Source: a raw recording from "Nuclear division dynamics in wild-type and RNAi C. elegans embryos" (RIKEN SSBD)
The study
A collection of 3D time-lapse DIC recordings of early C. elegans embryos, either wild type (N2) or with one gene silenced by RNAi, made to measure nuclear division dynamics. The paper is not supplied with this record.

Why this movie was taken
It is one recording of many, and one of three listed here for RNAi of eif-3.D (R08D7.3), a gene named for a subunit of translation initiation factor 3; four wild-type recordings are listed for comparison. It was not chosen for what it shows and may be uneventful. Imaging is label-free DIC, so there is no fluorescent marker and grey levels are optical contrast. The six panels (three by two, in reading order) are six focal planes of the same embryo, 3.5 µm apart, so a nucleus can pass from one panel to the next. Stated scale 0.158 µm per pixel; frames were shrunk, and whether the scale is for the shrunken image is not said. 180 frames, 40 s apart, 0 to 119.3 min; time since fertilisation is not recorded and anterior is not marked. Each frame was divided by its median brightness, so overall brightness changes cannot be read. 23 frames are missing and black; they are not events.

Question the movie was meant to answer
When and where do nuclei divide in an early embryo after eif-3.D RNAi, and does this differ from wild type?

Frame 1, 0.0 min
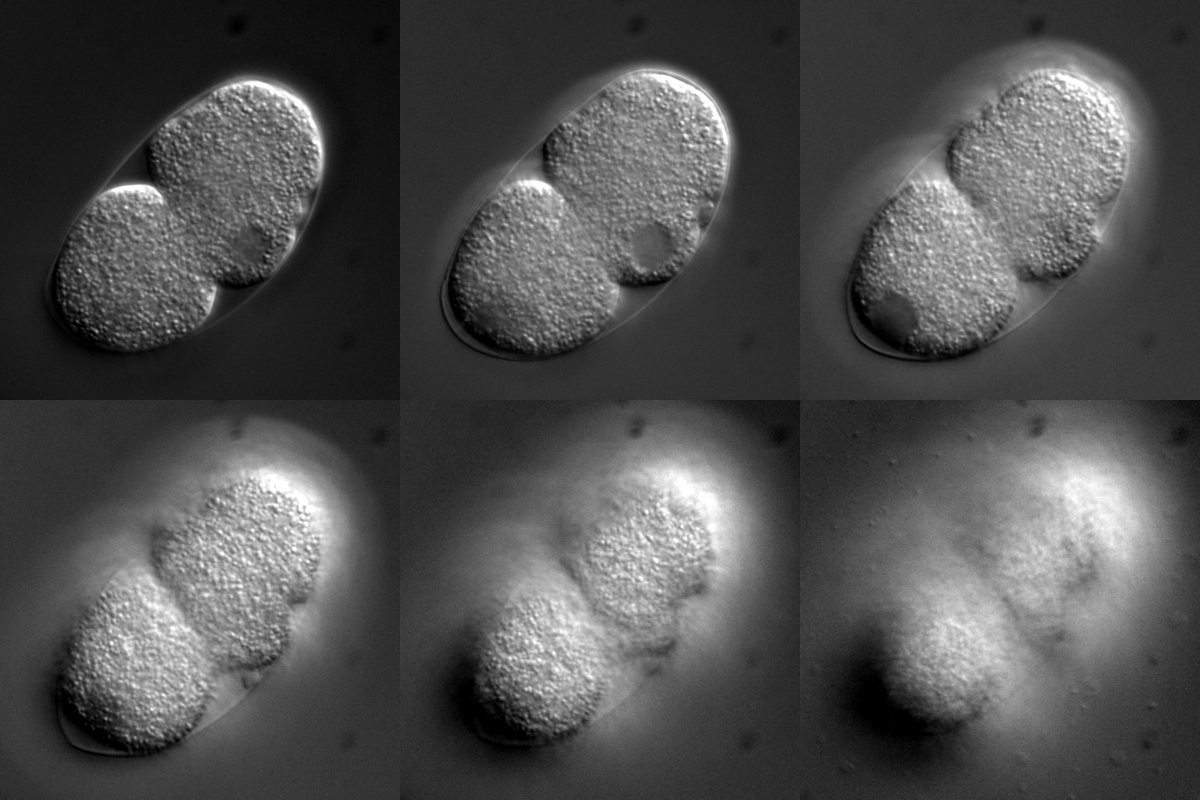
This is a newly fertilised *C. elegans* embryo inside its eggshell, probably still one cell and at pseudocleavage. The two lobes look like daughters, but granular cytoplasm runs between them in the upper planes without a clear membrane, and the two nuclei sit far off-centre. Each nucleus is a smooth disc because yolk granules and other organelles, which roughen the cytoplasm in DIC, are excluded from it.

The nucleus against the far pole is probably the sperm pronucleus, making that pole the posterior. The other, beside the furrow in the opposite lobe, would be the oocyte pronucleus. Actomyosin contractility normally retreats from the sperm-associated centrosomes as PAR polarity forms, leaving a smooth posterior, a ruffled anterior and a transient furrow between them. The notched cortex of the presumed anterior lobe fits this.

In wild type the furrow then relaxes, the pronuclei meet, and an off-centre spindle divides the zygote into a larger AB and a smaller P1, with AB dividing first. These cycles run largely on maternal mRNA and protein, so depleting an eIF3 subunit asks whether reduced translation, for example of cyclins, alters division timing or position. Nothing here yet shows a defect; pronuclear meeting would confirm the stage.

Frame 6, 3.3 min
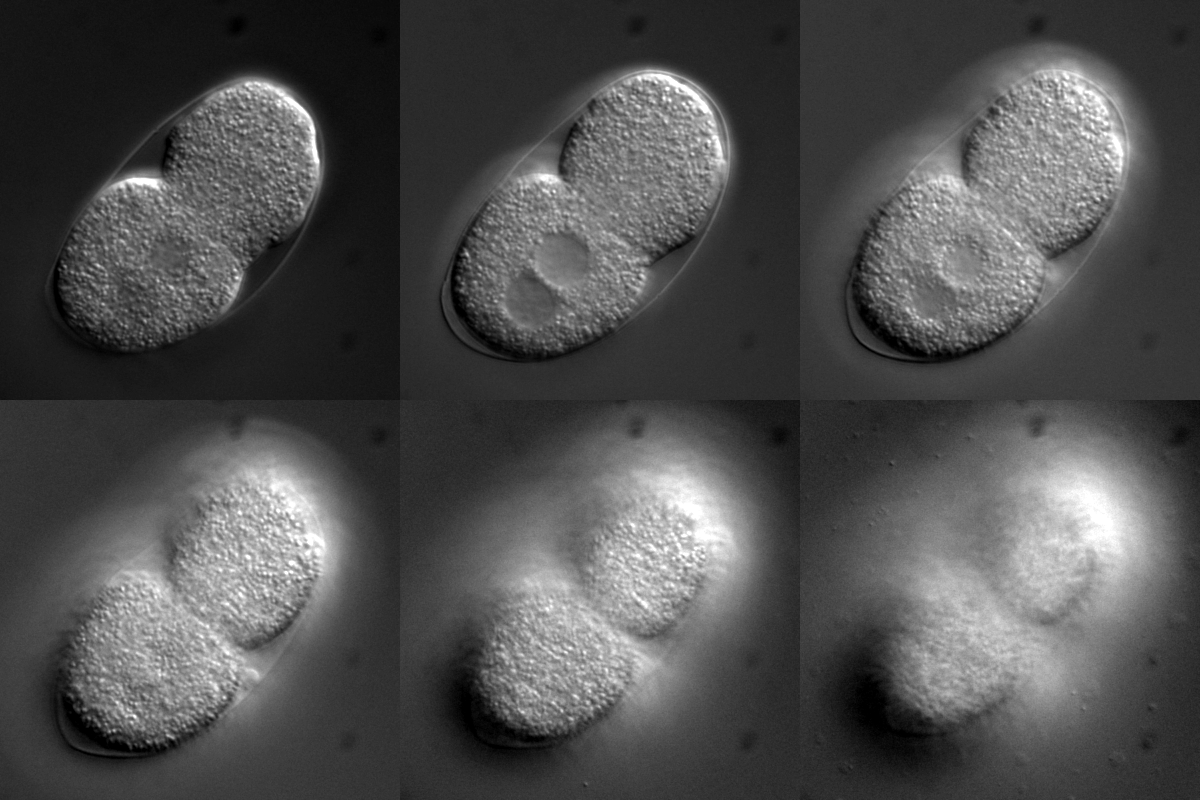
The two pronuclei have met, which confirms that this is still a single zygote: the presumed oocyte pronucleus passed straight through the neck between the lobes, so no membrane separates them. It crept at first, crossed the furrow at about 2 to 2.7 min, then covered its longest step just before contact. In wild type, dynein draws the oocyte pronucleus along microtubules from the sperm centrosomes. Speeding up as it nears the sperm asters fits that pull, although neither microtubules nor motors are visible here.

The sperm pronucleus moved more slowly off its pole and toward the upper planes, probably as its asters began centring. Meeting in its half supports calling that half posterior.

The anterior cortex has lost most of its notches, so contractility there is probably easing, yet the pseudocleavage furrow remains deep. Migration and meeting look wild-type in pattern, so eif-3.D RNAi has not blocked them; centration and rotation of the paired pronuclei would normally follow.

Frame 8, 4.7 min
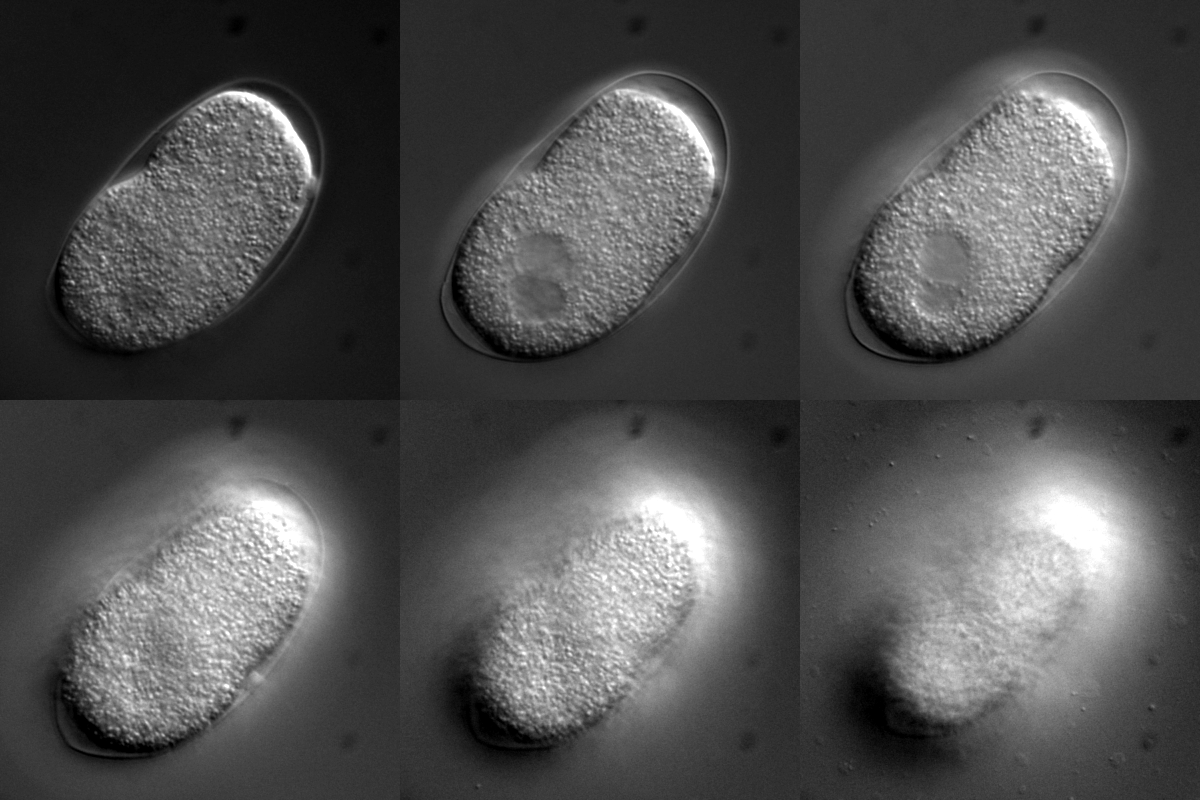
The zygote is relaxing its pseudocleavage furrow: within 80 seconds the deep constriction opens until only a shallow dent remains on one side, and granular cytoplasm runs unbroken through the middle. This confirms that the furrow was transient and no cell boundary had formed. Its cortical actomyosin has probably lost tension there, as in wild type. As the furrow opens, the cell becomes a shorter, wider ellipsoid and its anterior end draws back from the eggshell, probably because cytoplasm refills the former waist.

The pronuclei now press together along a flattened contact, consistent with asters holding them together. The pair has shifted deeper, toward mid-thickness, but remains in the posterior half, so centration along the long axis has not visibly progressed. The line joining them has tilted away from that axis; this could be early rotation, but the change is small. Both nuclei still have distinct outlines, so mitosis has not visibly begun, and nothing yet separates this embryo from wild type.

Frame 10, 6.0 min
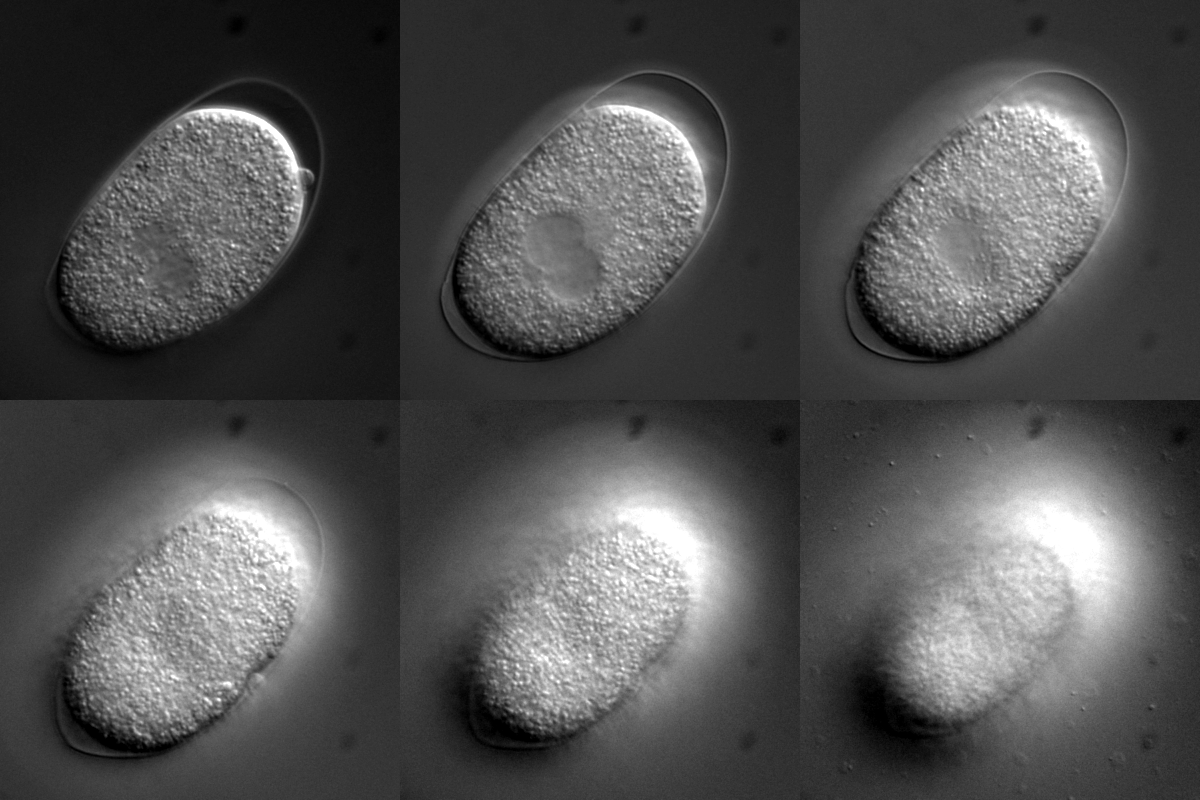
The paired pronuclei are now centring and rotating together. Over 80 seconds they move about a tenth of the cell's length toward the middle, mostly along the long axis, though they remain slightly posterior. The line joining them turns roughly another 25 degrees and now lies nearly across the cell, which strengthens the earlier hint of rotation. In wild type, the two centrosomes flank the junction between the pronuclei, so this turn brings their axis toward the long axis, where the first spindle will form. Dynein pulling on astral microtubules probably drives both movements. The smoother cytoplasm at the anterior-side notch between the pronuclei may mark one aster.

The boundary between the pronuclei is fainter, perhaps because their envelopes are changing before mitosis or simply because they have tilted in depth. Their shared outline persists, so nuclear envelope breakdown is not evident.

The pseudocleavage furrow has gone, leaving a smooth ellipsoid. A small body at the anterior flank is probably a polar body, supporting the polarity assignment. No eif-3.D defect is visible.

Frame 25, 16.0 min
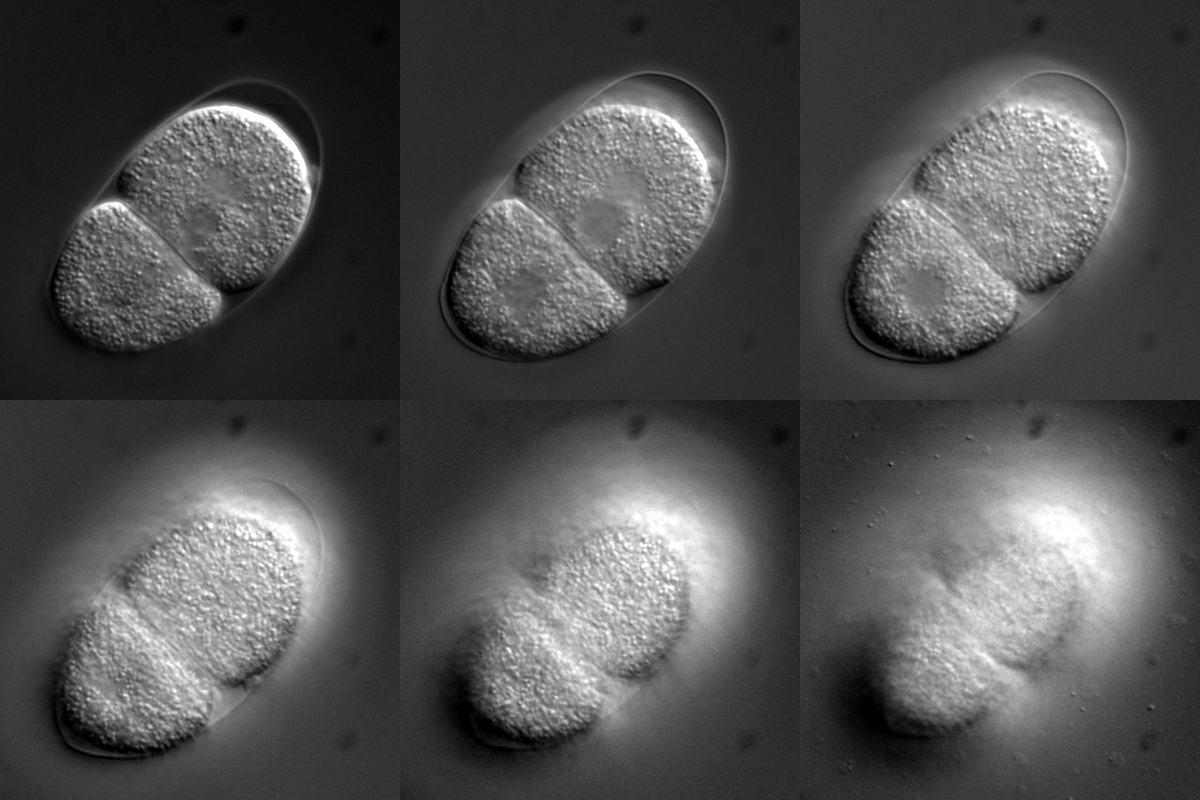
The zygote has completed its first mitosis and divided into a larger AB and a smaller P1. This unequal cut, with AB taking a little under three-fifths of the length, supports the earlier polarity assignment. The paired pronuclei became more central by 8 min, then lost their outlines by about 9.3 min, consistent with nuclear envelope breakdown. By 10.7 min a smooth elongated zone excluded granules, probably the spindle, though DIC cannot show its microtubules.

The furrow formed after 10.7 min, was deep by 12.7 min and had separated the cells by 14.7 min, presumably through an actomyosin ring positioned by spindle signals. In wild type, stronger cortical pulling toward the posterior displaces the spindle, producing this asymmetry.

AB now has a rebuilt, smooth nucleus near P1; P1's clear region probably contains its nucleus and surrounding aster, but the outline is less distinct. eif-3.D RNAi has not prevented polarity, mitosis or cytokinesis; whether AB still divides before P1 is the next comparison.

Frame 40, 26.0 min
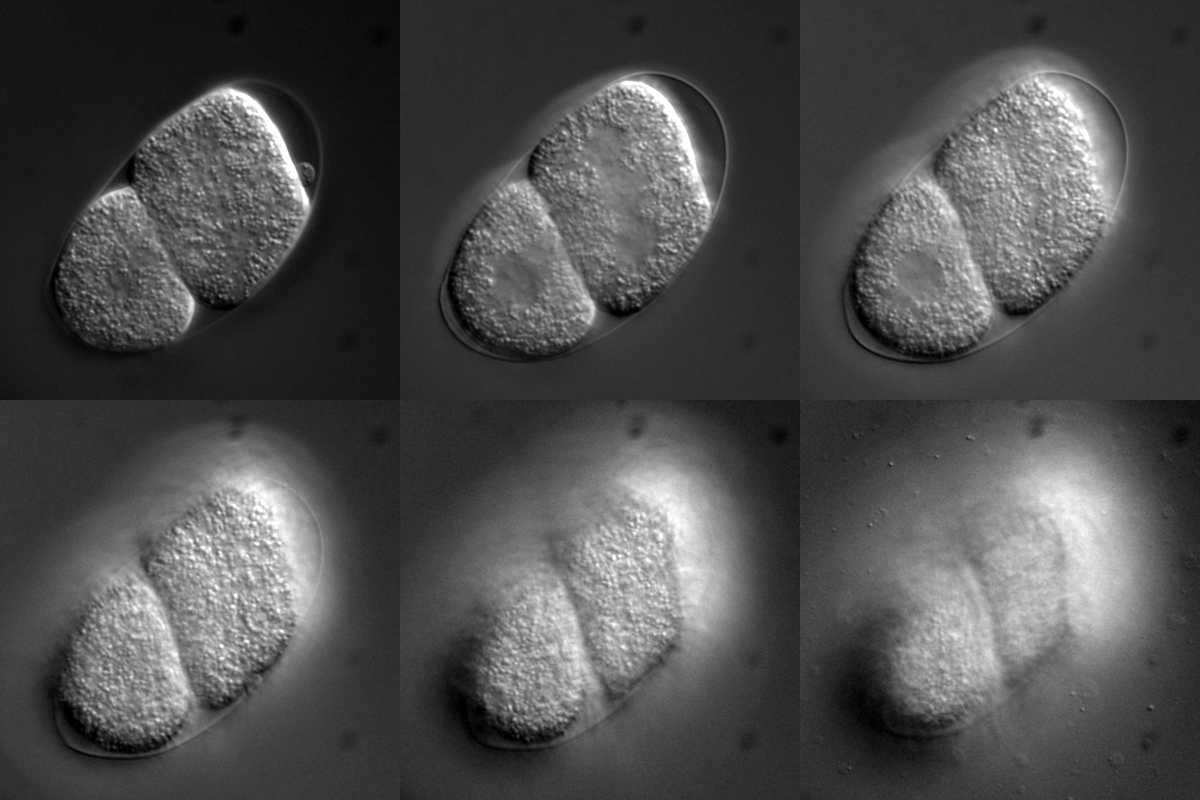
AB has entered mitosis ahead of P1, the same order as in wild type, so eif-3.D RNAi has not erased this asynchrony. Both nuclei first grew as interphase proceeded, and AB's moved from beside P1 toward its cell's centre, probably carried by its centrosomes and microtubules. AB also rounded up and bulged into P1 by 19 to 22.7 min, suggesting it had the higher cortical tension.

AB's nucleus was intact at 22.7 min and is gone by 26 min. In its place a granule-poor band links two clear areas, probably a late, anaphase-like spindle with an aster at each end. The spindle lies across the long axis but obliquely. AB has lengthened and skewed inside the shell, tilting its contact with P1; no furrow is clear yet.

P1 keeps a visible nucleus. In wild type, its lag reflects PAR-dependent differences in cell-cycle regulators such as PLK-1 and CDC-25, plus stronger checkpoint delay. AB's interval since first cytokinesis, roughly 12 minutes, needs the controls for comparison.

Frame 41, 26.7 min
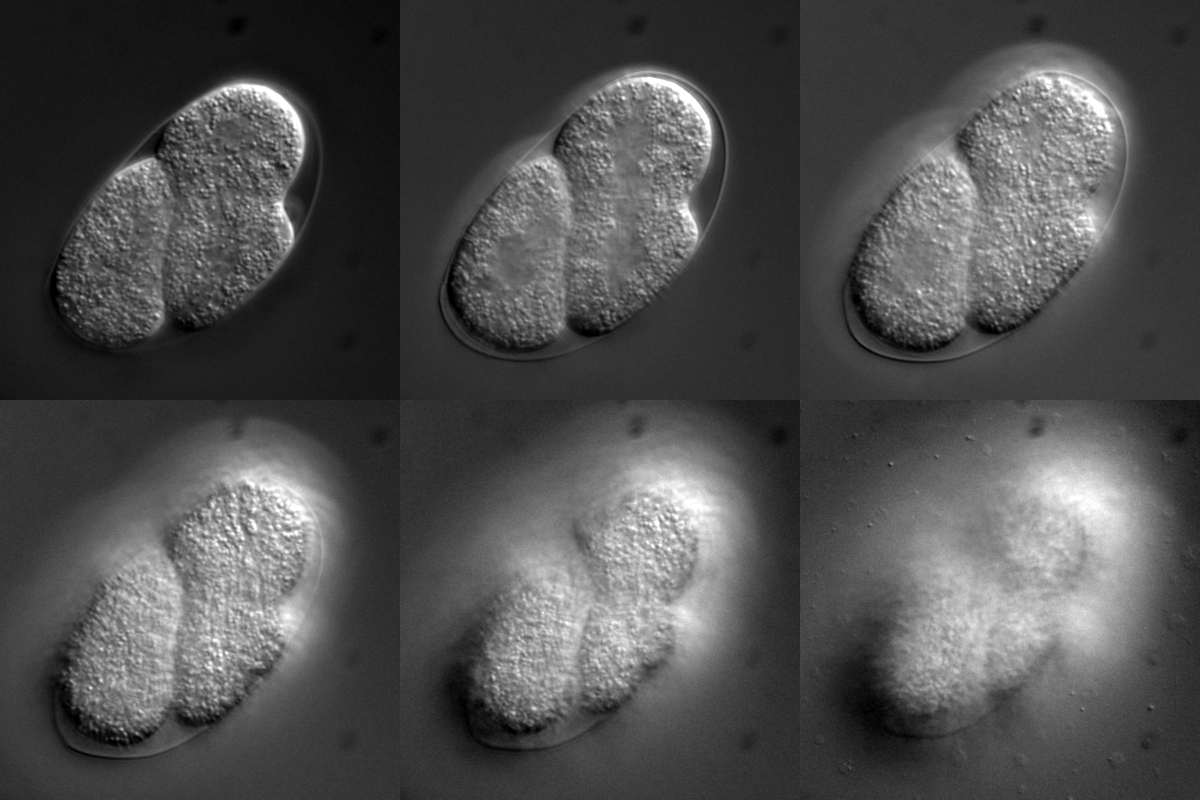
AB has started cytokinesis and is swinging round inside the shell, the first visible step toward a dorsal-ventral axis. Its cleavage furrow now cuts in from the free surface opposite P1, where there was none 40 seconds earlier. No matching indentation shows on the P1 side in the upper planes, so ingression there is one-sided so far, although deeper down AB already looks two-lobed. The two granule-poor areas lie either side of the furrow, as expected if the midzone and asters of a late-anaphase spindle focus actomyosin contraction there.

The spindle and the AB-P1 contact turn together by about 20 degrees, bringing AB's division axis nearer the long axis. The elongating spindle probably makes AB too long to lie crosswise, so the shell forces it to skew. One prospective daughter moves anteriorly (future ABa), the other beside P1 (future ABp, normally dorsal).

P1 is stretched alongside, and its nuclear outline has become diffuse. It may be entering mitosis, although tilt or movement out of focus could also explain this.

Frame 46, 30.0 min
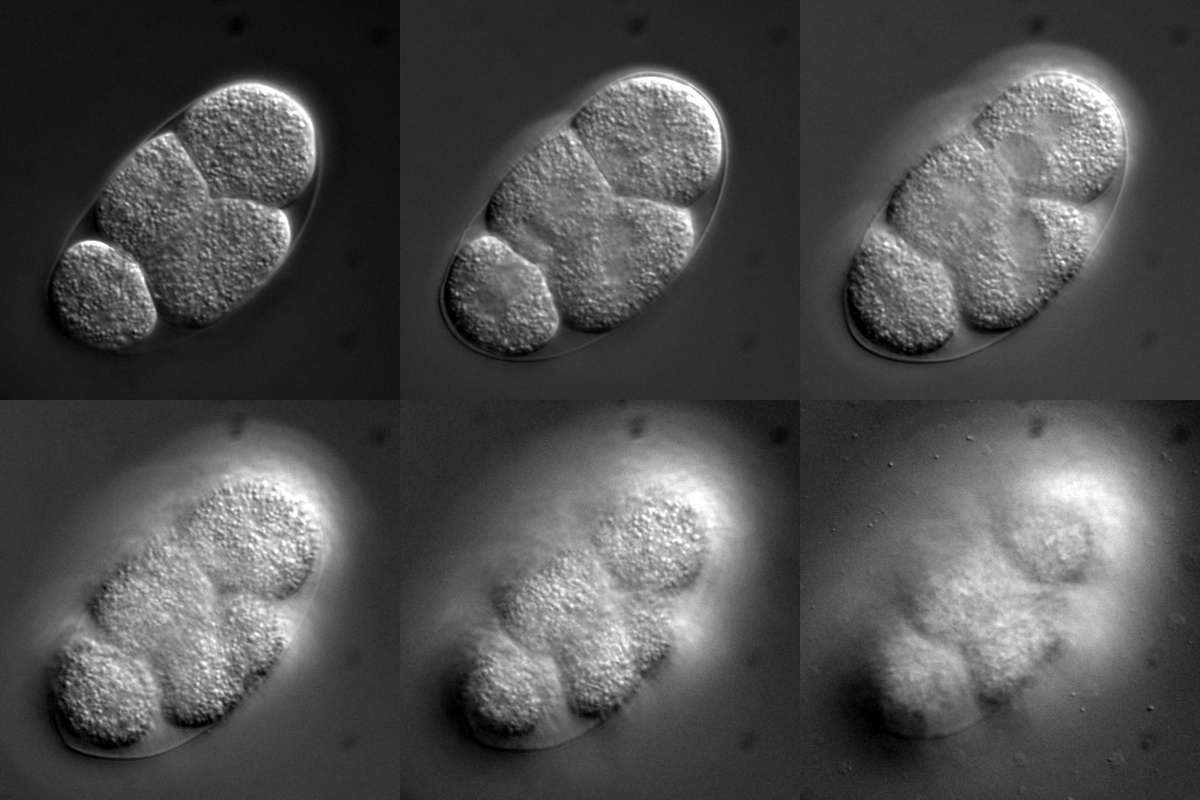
The embryo has gone from two cells to four in just over three minutes, with P1 following AB into cytokinesis. AB's one-sided furrow cut rapidly toward P1 by 27.3 min and left a boundary in the upper planes by 28 min. P1 began to constrict by 28.7 min, first clearly in the deeper planes, and had largely pinched by 29.3 min. P1's diffuse nucleus at 26.7 min was therefore probably mitosis. The lag of roughly 2 min between furrow onsets is close to the wild-type delay.

P1's cut was unequal: the smaller daughter at the posterior pole is P2, and the larger is EMS. EMS has pushed up against ABa, while ABp lies alongside EMS and reaches P2. This rhomboid layout makes ABp's side dorsal and EMS's ventral. In wild type, these contacts let P2 send Notch signals to ABp and Wnt signals to EMS, though signalling cannot be seen here. ABa and ABp already show smooth areas near EMS, probably re-forming nuclei. eif-3.D RNAi has not disrupted division order or placement.

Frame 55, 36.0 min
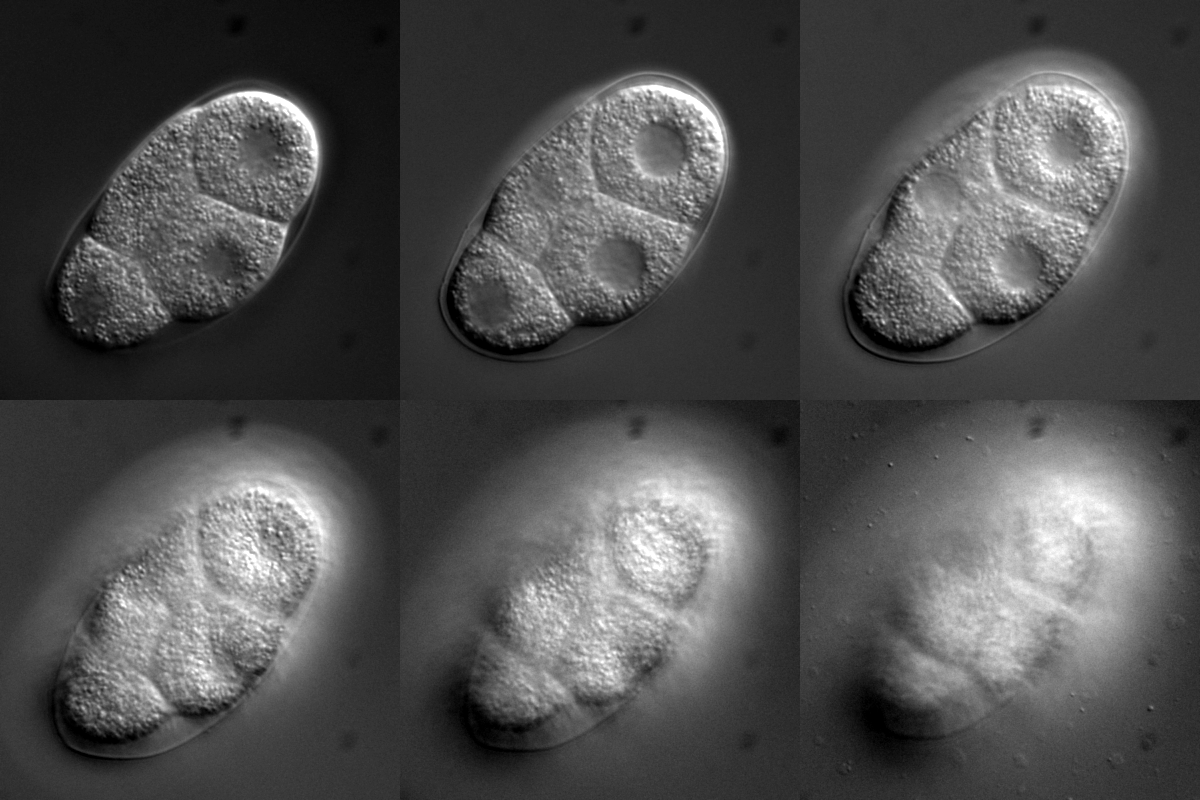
All four cells are now in interphase, rebuilding their nuclei and spreading against one another. The ABa and ABp nuclei were round and distinct by 32 min. They then enlarged and moved from beside EMS toward their cell centres and into higher planes, probably carried by centrosomes and microtubules while nuclear import swelled them. P2's nucleus became clear around 33 min. EMS's was clear last, by 36 min, lying off-centre near its ventral free surface. The head start of the AB pair fits AB's earlier division; all four nuclei remain intact, so none has visibly entered the next mitosis.

The cells stayed rounded until about 34 min. By 36 min the clefts between ABa and ABp and between P2 and ABp have largely closed, and P2 has flattened along its neighbours. Cortical tension has probably dropped after cytokinesis, letting adhesion broaden the contacts. The wider P2-ABp interface supports the earlier contact map, where Notch signalling would normally act. No eif-3.D defect is evident; the next AB divisions will test timing.

